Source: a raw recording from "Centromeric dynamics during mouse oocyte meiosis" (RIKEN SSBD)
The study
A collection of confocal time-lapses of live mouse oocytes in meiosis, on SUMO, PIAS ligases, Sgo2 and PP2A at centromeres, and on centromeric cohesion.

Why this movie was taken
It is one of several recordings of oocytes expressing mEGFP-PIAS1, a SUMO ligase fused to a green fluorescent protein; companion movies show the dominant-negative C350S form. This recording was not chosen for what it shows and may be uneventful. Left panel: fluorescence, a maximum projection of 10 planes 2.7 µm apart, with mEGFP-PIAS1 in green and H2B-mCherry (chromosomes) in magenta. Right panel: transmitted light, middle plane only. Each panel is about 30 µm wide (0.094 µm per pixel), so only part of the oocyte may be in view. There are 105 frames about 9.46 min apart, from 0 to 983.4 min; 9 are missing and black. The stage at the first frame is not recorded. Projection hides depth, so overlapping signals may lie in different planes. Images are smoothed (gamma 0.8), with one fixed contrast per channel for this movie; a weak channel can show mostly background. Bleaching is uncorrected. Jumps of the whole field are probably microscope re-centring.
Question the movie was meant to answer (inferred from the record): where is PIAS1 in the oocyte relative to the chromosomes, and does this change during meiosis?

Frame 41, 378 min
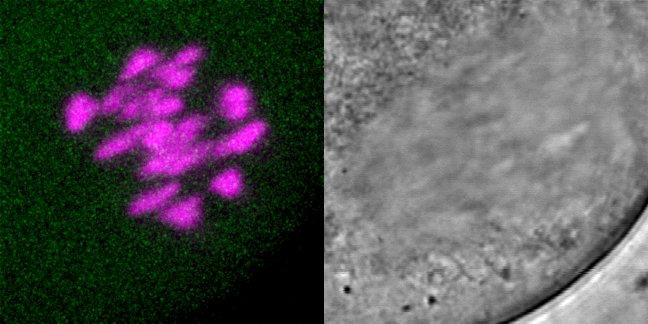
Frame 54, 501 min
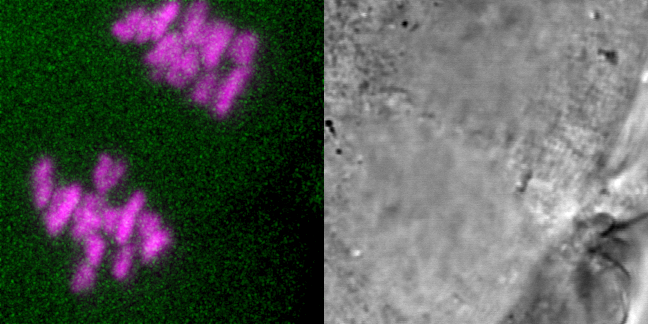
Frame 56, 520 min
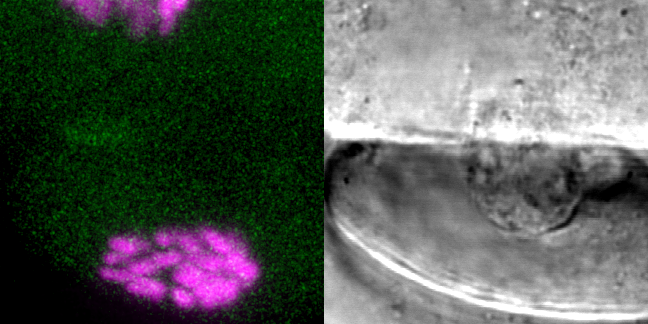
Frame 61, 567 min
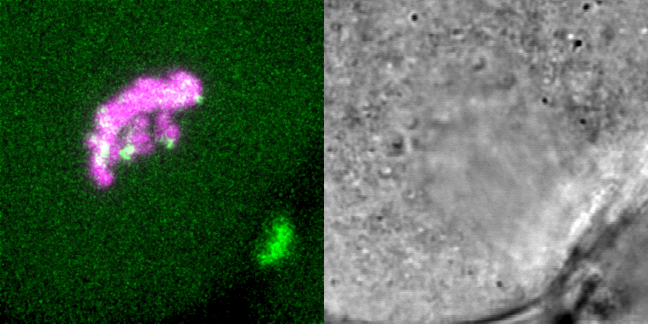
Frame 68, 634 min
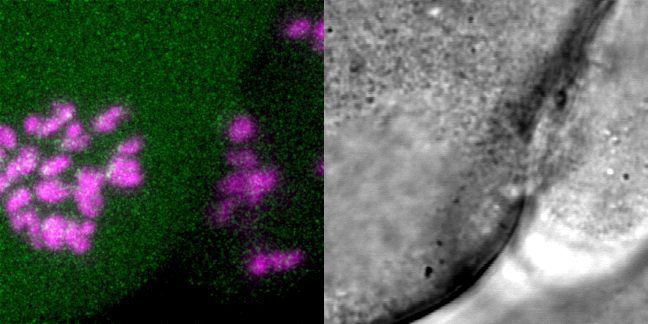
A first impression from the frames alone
MEGFP-PIAS1 builds a bright, short-lived plate at the meiosis I division site. Seen: no PIAS1 structure lies between the sets at 501 min. A faint streak across the spindle axis appears at 520 min, is the brightest PIAS1 structure in view by 530 min, shortens and thickens to 558 min, and is a weak, broken patch by 586 min. Its compaction during furrowing fits a central spindle narrowing into a midbody (inference). Established: in C. elegans oocytes, SUMO and the PIAS ligase GEI-17 move from chromosomes to the anaphase midzone. A similar pool in a mammalian oocyte would extend PIAS1 action from chromosomes to cytokinesis. The background mentions only chromosomes. Delay after anaphase onset is about 20-40 min, so it is not simply material left behind by the separating chromosomes.

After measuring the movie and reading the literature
PIAS1 plate appears where the polar body forms
In one mouse egg cell, about half an hour after the chromosomes separated in the first division, a tagged SUMO enzyme (PIAS1) built up for roughly an hour in a small plate without visible chromosomes where the polar body pinches off; a second, badly dividing egg cell showed a similar but ambiguous patch.

What cannot be tested comes first. These movies have no tubulin or midzone label, no tag-only control, no endogenous stain and no usable C350S division: L30 shows no anaphase and L26's division site is in view only at frame 46, too early.

The observation holds. In the main oocyte, nothing stands between the homologues in the first anaphase frames, 54-55. A faint streak appears at frame 56 (5.0 robust SD, against 3.6 for the strongest noise one frame before). One frame later it is a bright plate, 5.8 by 1.9 µm. It gains signal until 558 min, thickens to 2.7 µm, then fades to a remnant by about 596-605 min. No H2B is detected in it. It stays 16-18 µm from the oocyte chromosomes while the field jumps. Projection hides depth, so its exact position between the sets is approximate (4 µm off axis at frame 57), but projection cannot make a bright object from nothing.

The count is small: a clean plate in 1 of 1 orderly anaphase. The only other opened wild-type movie reaching anaphase, L11, has lagging chromosomes. A transverse patch forms among them at a similar delay and is about a quarter free of H2B at frames 70-71, but from frame 72 it overlaps chromosomes almost fully. L1 and L14 do not divide in the frames viewed.

Recruitment of the fusion to the central spindle and midbody remains the best reading, by place, shape and timing, but it is inferred. Several results limit it. Plate and chromosomes brighten together in the main oocyte, yet in L11 the chromosomes load first, so shared timing is not a rule. Green threads with little H2B occur in L11, and threads also appear in undividing L1, so the fusion can mark such lines outside a midzone. Overexpression may be enough to put it there. The polar body of the main oocyte seems to be reabsorbed at frames 72-78, so nothing here shows that PIAS1 acts in cytokinesis.

The nearest paper opened is PMC6679583: in worm oocytes SUMO and the PIAS ligase GEI-17 occupy the early anaphase central spindle, then vanish; PMC6138424 finds GEI-17 diffuse on the spindle. In mouse oocytes SENP3 lies between separating chromosomes (PMC4616058), while SUMO-2/3 was seen only on chromosomes in anaphase I (PMC11496499), which argues against much SUMO-2/3 conjugation at the plate. What is left as new is the mouse protein, its late arrival and its persistence at the polar-body site. The probable source, Ding et al. 2018, could not be read, and its Fig. S2C may already show this.

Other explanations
1. Overexpressed fusion sticking non-specifically to dense microtubules or the midbody (about 0.45 as the reason it is there). For: no tag-only control; green threads in L1 and L11. Against: narrow time window in the main oocyte.
2. Residue shed from chromosomes (about 0.08). Against: no object between the sets at f54-55, then growth to f60. Not excluded: transfer through cytoplasm.
3. PIAS1 on a chromatin bridge, lagging chromosome or stretched centromeric thread (about 0.12 in main; open in L11). Against in main: no detectable H2B, broad 5-6 µm plate transverse to the division. For: H2B-poor threads and lagging chromosomes in L11.
4. Furrow folding or autofluorescent debris (about 0.03). Against: cytoplasmic green is low at the furrow; the object is several-fold above local background and transient.
5. Projection, display or splice artefact (about 0.02). The maximum projection (10 planes, 2.7 µm apart) raises noise and hides depth: it could place the plate falsely between the sets and could make L11's patch seem to overlap chromosomes. It cannot create a bright green object with no source. Smoothing and gamma affect shape and ratios; contrast is fixed and the distance to chromosomes survives field jumps. Missing f53 blurs anaphase onset by up to two frames.
6. Dependence on ligase activity: cannot tell. L26's site is probably out of field after f46 (chromosome centroid y 126-175 px, against a plate 175-195 px from its set in main).

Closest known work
NEAREST, PMC6679583 (opened): C. elegans oocytes; SUMO rises after anaphase onset, spreads through the central spindle and drops by about 100 s, and the PIAS orthologue GEI-17 behaves similarly. Same: a PIAS ligase between separating homologues in oocyte anaphase I. Differs: worm, where it comes from a ring already between homologues and peaks early. Left as new: the mouse protein, its late arrival and its persistence at the polar-body division site, in one clean case.
PMC6138424 (opened): GEI-17 and UBC-9 leave the rings in early anaphase and become diffuse across the spindle.
PMC5222697 (abstract only): GEI-17 builds the metaphase ring complex.
PMC4616058 (opened): mouse oocyte, SUMO protease SENP3 lies between separating chromosomes at anaphase-telophase I; same place, opposite enzyme.
PMC11496499 (opened): mouse oocyte anaphase I, Aurora B in the midzone but SUMO-2/3 only on chromosomes; argues against abundant SUMO-2/3 conjugation here.
PMC8206635 (opened): review; the passages found give no PIAS1 midzone.
PMC1762334 (opened): PIASγ in human cells; passages read concern centromeres and chromosomes.
PMC12436617 (opened): cites Ding 2018 for SUMO/PIAS in cohesion after anaphase I only.
PMC5171826, PMC4652202 (abstracts only): Kif2a and Cep55 reach the telophase midbody of mouse oocytes, so the location is common.
PMC9913629 (abstract only): Aurora B-SUMO declines from anaphase in human cells.

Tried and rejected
First threshold (bg + 14, light smoothing) gave noise blobs in metaphase and was replaced by 2.5 px smoothing with a noise-scaled threshold. L26 rejected as a negative control: site out of field after f46. L1, L14 and L30 rejected as negatives: no anaphase in frames viewed. Cross-movie brightness rejected: contrast is set per movie. L11 rejected as a clean repeat: lagging chromosomes overlap the patch. My earlier idea that plate and chromosomes always load together was dropped: L11 chromosomes load first. A final search on PIAS at the midbody could not be run (none left), though two earlier ones were.

